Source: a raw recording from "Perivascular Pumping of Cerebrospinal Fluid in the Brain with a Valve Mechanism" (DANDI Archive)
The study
The authors use two-photon microscopy in living mice to image penetrating branches of the middle cerebral artery at two depths (0 and 100 µm), with air puffs to the whiskers to study functional hyperemia, the blood-flow response to neural activity. They ask how arterial wall motion could move cerebrospinal fluid along the spaces around these vessels.

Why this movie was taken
It is one of many similar recordings across mice and both depths, not chosen for what it shows, so it may be uneventful. This one is at 0 µm, the upper plane. One grayscale panel: FITC dye in the blood makes vessel lumens bright, so their width reports vessel diameter; the vessel wall and the fluid space around it are not labelled. The round profile near the centre is the penetrating artery in cross-section; other vessels lie around it. Baseline 0 to 30 s, air puffs 30 to 60 s (protocol timing), no stimulus 60 to 89 s. There are 178 frames, each averaging 57 raw frames (about 0.5 s), so heartbeat pulsation is not resolved. Contrast is fixed, enlargement is 3x, and no motion or bleaching correction was applied. Comb-like edges would be a scan artefact. Scale not recorded; the view may be rotated or mirrored.

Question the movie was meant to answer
Does the artery's diameter change around whisker stimulation and, if so, when and how?

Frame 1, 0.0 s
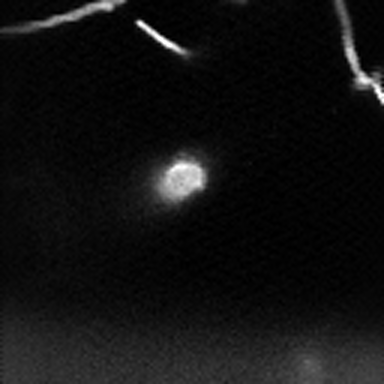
A penetrating branch of the middle cerebral artery carries blood from the cortical surface into the tissue, and its tone sets how much reaches the capillaries below. FITC-labelled plasma fills its lumen, cut across here as a bright, slightly oblong profile, with a softer shoulder on one side that probably means the vessel runs obliquely through this plane. The unlabelled dark surround holds the endothelium, the ring of smooth muscle, the perivascular space and its astrocyte endfeet, so only the inner edge of the wall can be followed. Thin vessels of capillary-like calibre cross nearby tissue. One of them holds a very bright plasma column that stops short of the larger vessel it seems to join, probably because a blood cell fills its mouth. The diffuse glow along one margin is probably out-of-focus plasma in a larger surface vessel.

In other work, whisker deflection excites barrel cortex neurons, and signals from neurons, astrocytes and endothelium relax arteriolar smooth muscle, so that penetrating arterioles widen to a peak within about 5 s of air puffs (PMC9780254). Because the wall borders a fluid space, that widening could push cerebrospinal fluid in and out along the vessel, as simulations predict (PMC7441569), while slow spontaneous vasomotion could do so at rest.

Now, at the start of baseline, the artery is open and perfused, with a brighter rim along part of its edge and a slightly dimmer core. One frame cannot reveal its level of tone or its resting range.

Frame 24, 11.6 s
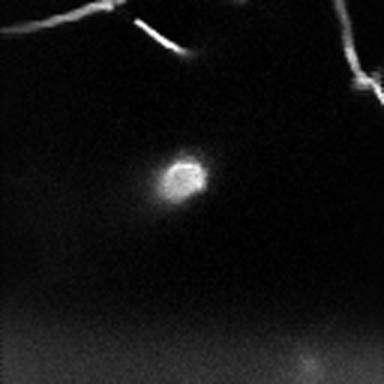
The artery widens a little from the start and then settles: its lumen is about 2% below its baseline average in the first 2 s, about 1.5% above it by 6 s, and stays near +1% to 11.6 s, with the same slightly oblong outline. Part of that change is probably the oblique vessel being sampled at another level, because its profile also slides sideways in the first few seconds. What remains, about 2%, is a size that slow vasomotion could give, so smooth muscle tone is not perfectly fixed at rest. Other cortical arterioles fluctuate at about 0.1 Hz, often by more than a stimulus response (PMC8270975).

A brighter rim follows part of the lumen's edge around a slightly dimmer core. Red cells exclude plasma dye and tend to travel centrally, so the rim is probably the plasma-rich layer beside the endothelium, although the vessel's tilt could contribute.

The nearby capillary is stalled. Its plasma column stops short of the junction with the larger vessel for the first 7.5 s, reaches back toward it as a fainter thread at 8.0 s, and is cut off again by 8.6 s with its near end slightly closer to the junction. A blood cell probably left the mouth and another took its place within a second, long before the puffs.

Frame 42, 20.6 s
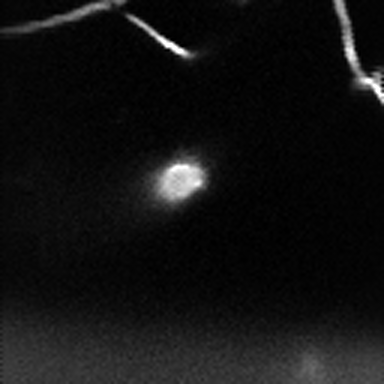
The artery makes a small resting swing: its lumen narrows by about 2% between 12 and 18.5 s and starts to widen again by 20 s, with little sideways motion at the narrowest point. This is in the range of slow vasomotion, so smooth muscle tone varies slightly before any puff. The sideways offset at 20.6 s is different: the neighbouring vessels hold their positions but change in brightness, so the tissue probably moved in depth across an oblique artery.

The larger change is in the nearby capillary. From 11.6 to 15.6 s a dark gap separates its very bright segment from the larger vessel it seems to join. Dye reaches into the gap around 16 s, and at 17.6 s the capillary is continuous but dimmer; it then brightens again, with a shorter gap near the junction that closes briefly at 19.6 s. Moving red cells would blur within each half-second average, so the lasting gap was probably a lodged blood cell, with cell-poor plasma beyond it, and the dimming may mark red cells passing again. Brief stalls of this kind, mostly under 8 s, occur spontaneously in other cortical capillaries (PMC10495839). This one ended before the artery reached its narrowest, so the two need not be linked.

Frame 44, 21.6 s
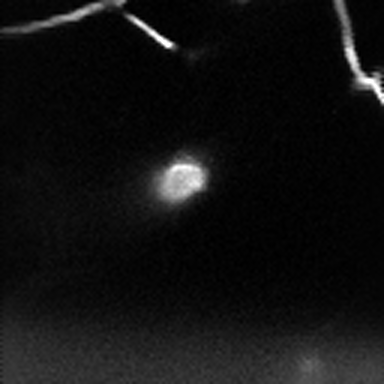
The capillary's flow is interrupted again, now at the end farther from its junction with the larger vessel. Its bright plasma column reaches that end at 20.6 s, the last stretch dims at 21.1 s, and by 21.6 s it is dark, leaving a sharp edge and only a faint trace of dye beyond. The dimming at 21.1 s already stops near the final edge, which suggests that one or more blood cells entered this stretch partway through that average and stayed through the next. The dark stretch is a few capillary widths long, so it could be a deformed white cell or a short train of red cells; the dye cannot say which. The remaining bright column is probably cell-poor plasma between this blockage and the gap near the junction. A focus shift is less likely because the neighbouring vessels keep their appearance.

The artery's lumen keeps its width, so arterial constriction is unlikely to be the cause. This precedes the puffs.

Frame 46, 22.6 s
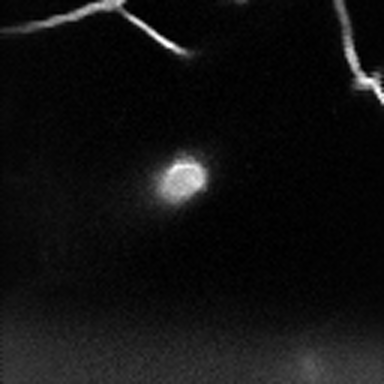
The capillary resumes flow: whatever blocked its far end has cleared within about a second, most likely because the lodged cell or cells moved on. At 22.1 s plasma already reaches into the stretch that was dark at 21.6 s, tapering toward the tip, and by 22.6 s dye fills it to the end and the gap near the junction has closed. The column is also dimmer and more even than the bright plasma segment at 21.6 s, probably because red cells are mixing back into it and displacing dye.

Because both interruptions clear together, the cells and plasma in this narrow tube probably moved as one file. Movement away from the junction would fit, but these half-second averages cannot prove direction. This particular stop was brief.

The artery is about 2% wider at 22.6 s than at 21.6 s, near the top of a small resting swing. Its profile slides slightly at the same time, so part of this is probably a change in the level sampled. The change is too small and too mixed with movement to count as the reason the capillary cleared, and it shows that baseline tone wanders by a few percent.

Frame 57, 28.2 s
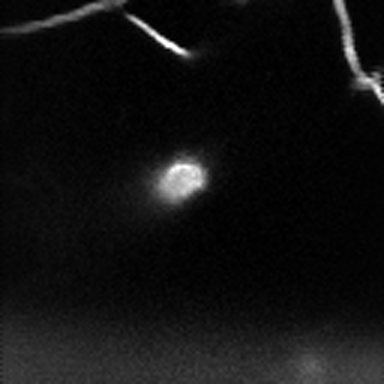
The capillary's connection is interrupted again at its mouth. The dye column joins the larger vessel at 22.6 s, but a dark gap has returned by about 24.6 s and persists to 28.2 s, while the segment beyond brightens and stays filled to its far end. A blood cell has probably lodged at the entrance again, leaving cell-poor plasma downstream. This capillary therefore stalls repeatedly, and recurrence at the same place suggests a local cause, such as a narrow mouth or a white cell clinging there. The junction itself dims at 28.2 s, so a small focus shift could exaggerate the gap in that frame.

The artery narrows by 2 to 3% over the same 5 to 6 s, back from the top of its small swing to just below its baseline average, and this remains after allowing for movement. Its smooth muscle probably drifts between slightly more and slightly less tone at rest. The reference for the puffs is therefore a band about 2% either side of the mean, not one fixed width. The mouth closed again while the artery was still near its widest, so arterial narrowing is unlikely to have started this stall.

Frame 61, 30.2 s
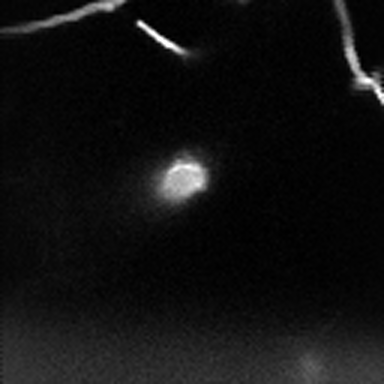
The stalled capillary shifts one step and halts again. Between 28.2 and 28.7 s the near end of its plasma column retreats from the junction by about two capillary widths, then holds there to 30.2 s, while its far end stays put, probably because the vessel leaves the imaging plane there. The cell or cells blocking the mouth have probably moved inward, pushing plasma ahead, or another cell has queued behind them. Either would fit flow away from the junction. The tissue sits at nearly the same position in the frames just before and after the step, so loss of focus is a poor explanation for it.

The artery reaches the narrowest point of late baseline at about 29.2 s, roughly 2% below average, and by 30.2 s is back near it. Part of the dip accompanies a small sideways slide of its profile. The widening thus begins just before the scheduled puffs, so its start looks like another turn of the resting swing rather than relaxation driven by the whiskers. The capillary's step also came before the puffs, so it is spontaneous.

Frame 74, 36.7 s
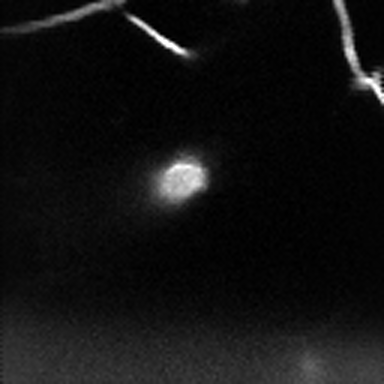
The penetrating artery widens slightly as the puffs begin. From its trough at 29.2 s the lumen gains about 4%, reaching roughly 3% above its baseline average near 34 s, and falls back to about +0.5% by 36.7 to 37 s. The timing would suit functional hyperemia, which in other penetrating arterioles peaks within about 5 s of air puffs (PMC9780254). However, the widening starts just before 30 s, is no larger than rises of 3 to 4% at rest, and roughly halves after allowing for the artery's sideways slide, which suggests that a different level of an oblique vessel was sampled. Smooth muscle may have relaxed a little, but the change cannot be told from spontaneous vasomotion. This branch may not serve the most strongly driven whisker columns, and any push on perivascular fluid would be small.

The capillary reopens briefly: its dye column reaches the junction at 31.2 s, a gap returns by 32.2 s, a fainter bridge appears at 33.7 s, and the gap shortens again by 36.7 s. Blood cells are probably still catching and slipping near the mouth. The same pattern occurred before the puffs, so these reopenings need not be functional hyperemia.

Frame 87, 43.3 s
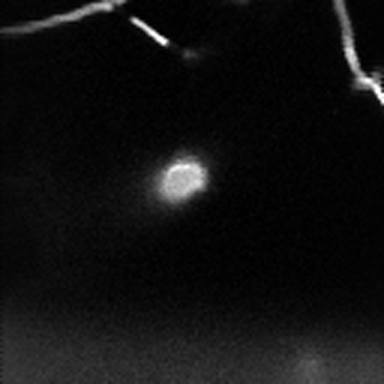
The capillary's contents slip several times, then halt with a new blockage. From 36.7 to 39.2 s the column stays bright with its near end just short of the junction. At 39.7 s the stretch nearest the mouth dims, at 40.2 s the dimming lies in the far half, and at 40.7 s a dimmer, continuous thread joins the column to the larger vessel, as expected if red cells were passing through. The mouth closes again by 41.2 s, and the far end dims once more at 41.7 s. At 42.8 s a dark stretch cuts the far half; by 43.3 s both its edges have moved farther from the junction and only a faint patch of dye remains beyond it. Probably one or more blood cells slipped in, advanced and paused, trapping cell-poor plasma between two blockages. The dimming moving from near to far at 39.7 to 40.2 s, and then the advancing dark stretch, favour flow away from the junction. Because similar slips occurred at rest, they need not reflect the puffs.

The artery stays about 1% wider than its baseline average, with the same outline and plasma rim, 13 s into stimulation. That is well inside its resting range, so no delayed dilation of more than a few percent has appeared.

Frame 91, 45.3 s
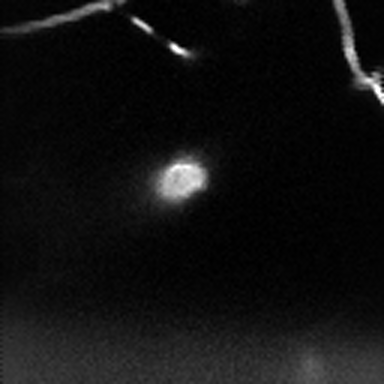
The capillary lets its contents move for about half a second, then stalls again with its cells rearranged. The two dark stretches at the mouth and in the far half stay in place through 43.8 s; at 44.3 s dye forms a dimmer, nearly continuous thread from close to the junction to the far end, as expected if cells and plasma moved during that average. By 44.8 s the column is split again, and both pieces hold to 45.3 s. The new dark stretch lies nearer the junction than the old one, yet is similarly about three capillary widths long. Probably a new cell or short train entered from the mouth while the previous one left, but the same cells sliding back toward the junction would look alike, so flow direction remains open.

The artery keeps its width and plasma rim about 15 s into the puffs, so this slip needed no visible dilation there.

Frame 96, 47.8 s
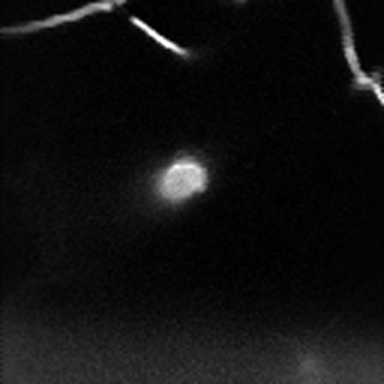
The capillary clears the blockage in its middle and refills with cell-poor plasma, then closes at its mouth again. At 45.8 s a continuous but dimmer dye column replaces the two bright pieces and reaches almost to the junction. Its tip is dimmer than its near half, as expected if the cell or short train that split the column passed through the far half during that average. This favours flow away from the junction, though a single half-second average cannot settle it. The whole column then brightens through 46.3 and 46.8 s, probably because plasma follows with few red cells. At 47.3 s a faint thread links it to the larger vessel, and by 47.8 s a clear gap separates them, much like the one at 45.3 s. Another cell has probably caught at the narrow mouth.

The artery looks about 3% narrower for a moment near 45.8 s, but its profile jumps sideways in the same frame, one of the largest such jumps so far, and brightens. The neighbouring vessels hold position, so this is probably a shift in depth across an oblique vessel rather than constriction. By 47.8 s the lumen is 1 to 2% above its baseline average. That is within the resting range almost 18 s into the puffs, so there is still no clear functional hyperemia in this segment.

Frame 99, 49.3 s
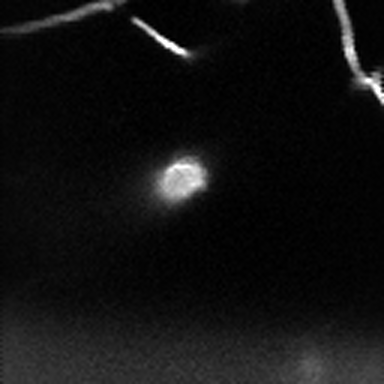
The capillary stays stalled: its mouth remains dark from 47.8 to 49.3 s, while the plasma column beyond keeps its length and stays filled to the far end. The cell probably lodged at the entrance has therefore not visibly moved for about 1.5 s. At 49.3 s the near half of the column looks thinner and dimmer, but the larger vessel it joins also dims, and detail sharpens in the artery and at the bend of the other thin vessel. Changes in all these vessels at once suggest a slight shift of the tissue through focus, not new cells entering the capillary.

The artery's plasma rim and darker core are more distinct at 49.3 s, probably for the same reason, while its lumen keeps nearly the same oblong outline. Its width is about 2% above its baseline average more than 19 s into the puffs, roughly half of which remains after allowing for the shift. Its smooth muscle may have relaxed slightly, but by no more than it varied at rest.

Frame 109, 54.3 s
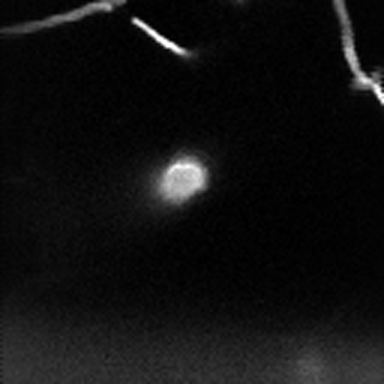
The capillary remains stalled, now for about 6.5 s since 47.8 s, about as long as its early baseline stalls. From 49.3 to 54.3 s its mouth stays dark, while the plasma column beyond keeps both ends in place and stays bright along its length. Passing red cells would dim or split the column, as they probably did at 44.3 and 45.8 s, so the cell lodged at the entrance has probably held and left cell-poor plasma standing beyond it. The near half, dimmer at 49.3 s, is bright again with the same outline, which supports a small focus shift then rather than cells entering.

The artery keeps its oblong outline and plasma rim 24 s into the puffs. Its lumen averages between 2 and 3% above baseline from 50 to 55 s, of which only about 1% remains after allowing for position and focus. In other awake mice, 30 s of air puffs brings a second, growing phase of arteriolar dilation (PMC9780254); nothing that stands clear of this vessel's resting swings appears here. Any wall-driven push on perivascular fluid would therefore be small.

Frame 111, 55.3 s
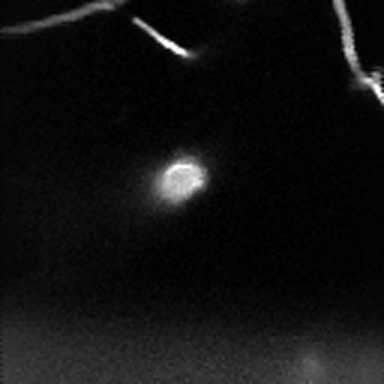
The tissue probably moved slightly through focus between 54.8 and 55.3 s, while the vessels themselves show no convincing change in tone or flow. The capillary's near half looks thinner and dimmer, the other thin vessel changes at its bend, and the artery's plasma rim sharpens as its profile slides a little sideways. This resembles 49.3 s, and a shared shift explains these changes better than separate events in each vessel. Because the artery probably runs obliquely, such a shift samples a slightly different level of it, so its slightly more slanted outline is not evidence of wall motion.

The artery's lumen is otherwise about as wide as before, 25 s into the puffs, so its smooth muscle still shows no visible relaxation. The capillary's mouth stays dark and its plasma column keeps both ends, so the cell probably lodged there has now held for about 7.5 s.

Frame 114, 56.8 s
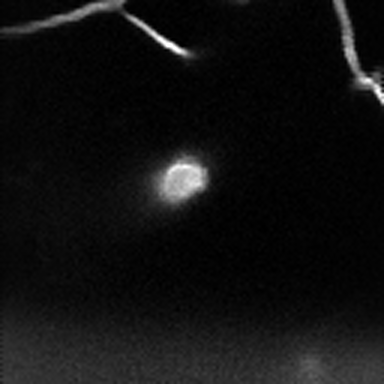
The capillary reopens at its mouth, ending a stall of about 8 s. Its plasma column stops short of the junction through 55.8 s, extends most of the way back by 56.3 s, and joins the larger vessel as a thinner, dimmer thread by 56.8 s, while its far end stays put. The lodged cell has probably left the entrance, but its route is unclear. A cell passing inward should briefly dim or split the column, and the far half stays bright at 56.3 s, so the cell may have slipped back into the larger vessel or crossed too quickly to register. The dimming near the mouth at 56.8 s could mean that red cells are entering again. The junction also sharpens, so a small focus shift may exaggerate the reconnection.

The artery keeps its width, oblong outline and plasma rim almost 27 s into the puffs. Because similar reopenings occurred at rest, this one need not be a response to stimulation.

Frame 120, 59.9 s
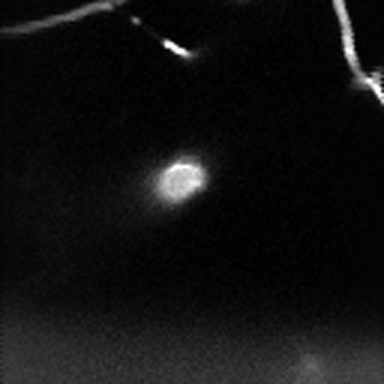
The capillary lets cells through and then stalls again as a new cell, or more likely a short train, enters its near half. At 57.3 s the far tip of the column goes dim for one half-second average while the rest stays bright, and by 57.8 s it is filled again. A cell probably passed out of the far end about a second after the mouth opened, which fits inward movement. The column then stays bright, with a short gap at the mouth, through 58.9 s. The near half thins at 59.4 s, and by 59.9 s a dark stretch about half as long again as the one at 45.3 s separates a small dye patch near the mouth from a bright far segment. A faint thread across the stretch may be plasma squeezed past the cells. Entry from the mouth fits flow away from the junction, but does not prove it. The junction dims too, so a small focus shift may exaggerate the gap, though the sharp edge of the bright far segment argues against that alone.

The artery keeps its outline and plasma rim apart from a slight sideways offset. As the puffs end by protocol timing, its average over those 30 s is about 2% wider than at baseline, and nearer 1% after allowing for movement. Because it swung about 2% either side of its mean at rest, this is not a clear dilation.

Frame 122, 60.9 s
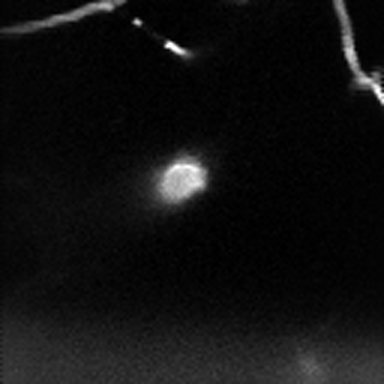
The capillary stays stalled, and the newly entered cell or short train settles after one last slip. Between 59.9 and 60.4 s both edges of the dark stretch move away from the junction by about half a capillary width, together with the plasma patch near the mouth, while the neighbouring vessels barely move. The cells therefore probably slid a little farther in, at constant length, and then held to 60.9 s. The patch and the larger vessel at the junction brighten while the dark stretch persists, so loss of focus is a weak explanation for it. The faint thread of dye also remains, which fits a thin plasma layer between the cells and the endothelium.

The artery keeps its oblong outline and plasma rim about 1 s after the scheduled end of the puffs, and is still about 2% wider than its baseline average. With no clear dilation to reverse, a fall would mean little yet; a delayed response or post-stimulus constriction would need more time to appear.

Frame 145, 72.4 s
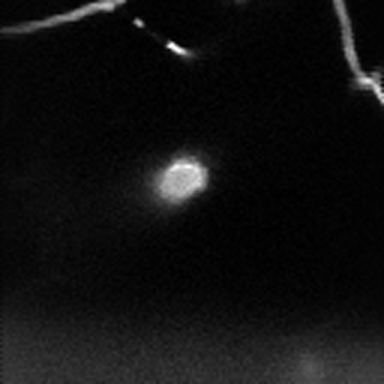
The capillary is in its longest stall so far, about 12.5 s since 59.9 s, but the blockage is not quite still. From 60.9 to 72.4 s both edges of the dark stretch move slowly away from the junction, together and by about a third of a capillary width, while the neighbouring vessels stay in place. The dark stretch keeps its length, and the plasma patch behind it grows longer. The cell or short train is therefore probably creeping inward against the endothelium, with plasma seeping past the mouth to fill the space behind it. The faint thread still bridges the two plasma pieces. So slow a movement would suit a stiff white cell, though a packed train of red cells with little driving pressure would look the same. Its direction favours flow away from the junction.

The artery keeps its oblong outline and plasma rim, and is now close to its widest, 3 to 4% above its baseline average and about 2.5% after allowing for movement. Its smooth muscle has probably relaxed slightly over the past tens of seconds. A rise that continues more than 12 s after the scheduled puffs fits a slow drift in tone better than a response to them, and the stall persists although the artery is, if anything, wider.

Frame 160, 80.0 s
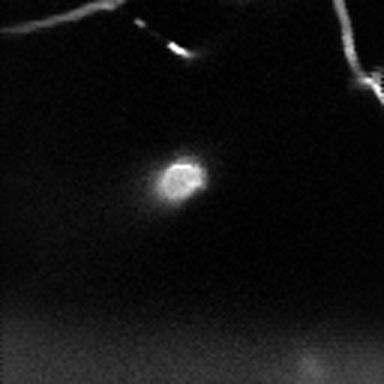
The capillary remains stalled, now for about 20 s since 59.9 s, while its blockage keeps creeping inward. By 80.0 s both edges of the dark stretch lie roughly half a capillary width farther from the junction than at 60.9 s, still the same distance apart, and the patch near the mouth has lengthened. The wedged cell or short train is therefore moving very slowly rather than held fast. The faint thread still bridges the two pieces. The patch dims at 76.5 s, recovers by 77.5 s and is dim again at 80.0 s, while the junction and the other thin vessel's bend also change; a small focus shift explains this better than cells entering. The neighbouring vessels stay filled, so the blockage appears confined to this branch; in other cortical networks, blood can reroute around a single stalled capillary.

The artery has come back a little from its widest, to about 2% above its baseline average, 20 s after the scheduled end of the puffs. Its slightly more ragged edge at 80.0 s comes with a sideways slide, so the exact figure is uncertain. Smooth muscle shows no undershoot and no more than a slight, slow change in tone.

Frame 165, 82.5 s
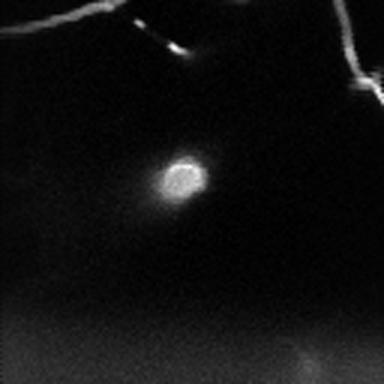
The artery shows no change in tone over this interval: its lumen keeps the same oblong outline and stays about 2% above its baseline average 22 s after the scheduled end of the puffs, and the plasma rim only becomes a little more continuous by 82.5 s. Smooth muscle has therefore probably settled at slightly lower tone than during baseline. The difference is small, outlasts the puffs and shows no undershoot, so it looks like drift rather than the tail of a response.

The capillary remains stalled, now for about 22.5 s. Over these 2.5 s its dark stretch keeps both edges to within the movement of the tissue, so any creep is too slow to show in so short a time. By 82.5 s the plasma patch near the mouth is brighter while the far segment is thinner and dimmer. With little movement of the blockage between them, these opposite changes probably mean that the capillary slopes in depth, so a small focus shift favours one end over the other. The slope would also fit the far end fading out as it leaves the plane.

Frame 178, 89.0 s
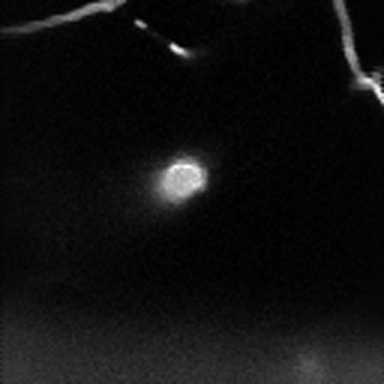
The artery ends the recording with the same oblong outline and plasma rim, and a lumen still about 2% wider than its baseline average at 89.0 s. Its smooth muscle made small, irregular swings of about 2% either side of the mean at rest and drifted slightly wider later, without returning to baseline after the puffs. There is no clear sign of functional hyperemia, and the swings could be weak vasomotion, although part of them follows tissue movement. Any push on perivascular fluid from slow changes in this segment was therefore probably small. Heartbeat pulsation is averaged out, so pulsatile pumping remains untested.

The capillary is still stalled, about 29 s after 59.9 s, with the dark stretch and its faint plasma thread intact. The stretch has crept inward throughout: since 60.9 s both edges have moved away from the junction by most of a capillary width, at a nearly constant pace and with no change in length, while the plasma patch behind has grown to about one and a half times its length. The cell or train is probably being pushed slowly along by a weak pressure difference. This longest stall began near the end of the puffs, but earlier stalls occurred at rest, so one coincidence does not link it to stimulation.

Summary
A penetrating artery delivers surface blood to cortical capillaries. Its smooth muscle sets the diameter, and in other work neural activity relaxes that muscle to raise flow. Here FITC-labelled plasma shows a lumen that keeps its oblong outline and varies by only a few percent. It swings about 2% either side of its mean at baseline (0 to 30 s), averages about 2% wider during the scheduled puffs (30 to 60 s) and about 3% wider in recovery (to 89 s). Roughly a third of each later difference goes with small movements of the tissue. Tone was therefore nearly steady, with weak resting swings and a slight drift, and any slow diameter-driven push on perivascular fluid was probably small.

A neighbouring capillary changed far more. It was already stalled at 0.0 s, with its plasma column short of the junction. Dye rejoined the larger vessel, fully or faintly, for about half a second to a second at a time, at 8.0, 17.6, 22.6, 31.2, 40.7, 47.3 and 56.8 s among others. Blood cells probably caught and slipped in the narrow tube. From 59.9 s a dark stretch split the column, and it crept away from the junction to the end.

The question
The artery showed no dilation or constriction that stands clear of its resting variation. It widened by about 4% from a trough at 29.2 s to a peak near 34 s, which would suit a response. But this began just before the scheduled puffs, matched a rise of similar size in the first 6 s of baseline, and about half of it went with a sideways slide of the profile. No return to baseline followed the end of the puffs. Measured the same way, the arteries in five other recordings of this dataset widened by 8 to 17% over 5 s during their puffs, so a typical response would have been obvious here. The movie therefore answers the question largely: there was no typical response, though one of a few percent cannot be excluded. Apparent narrowing near 45.8 s fits tissue movement. Puff delivery rests on protocol timing, and this branch may not serve the stimulated whiskers. Heartbeat pulsation is averaged out, so it remains untested.

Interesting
1. One capillary stalled repeatedly, with its mouth interrupted in about four-fifths of frames both at baseline and during the puffs, and the state of its mouth did not follow the artery's width. A narrow mouth, an adherent white cell or low driving pressure could cause this. I am fairly confident of the stalls, less of the cause. Fast line scans, with labelled leukocytes and pericytes, would test it.

2. The final dark stretch slid about half a capillary width in the half second after 59.9 s, then crept steadily by most of another width until 89.0 s, both edges together, while neighbouring vessels held position. Blood cells were probably pushed slowly inward, which favours flow away from the junction, as does the dark stretch that advanced between 42.8 and 43.3 s. Confidence is high for the displacement, moderate for the direction. Raw-frame kymographs with labelled red cells could test this.

3. The artery's bright plasma rim is strongest along one side, in every frame shown. It could be an uneven cell-poor layer, perhaps shaped by a nearby branch or bend, or simply vessel tilt. Confidence is low. Labelled red cells and a z-stack would separate these.

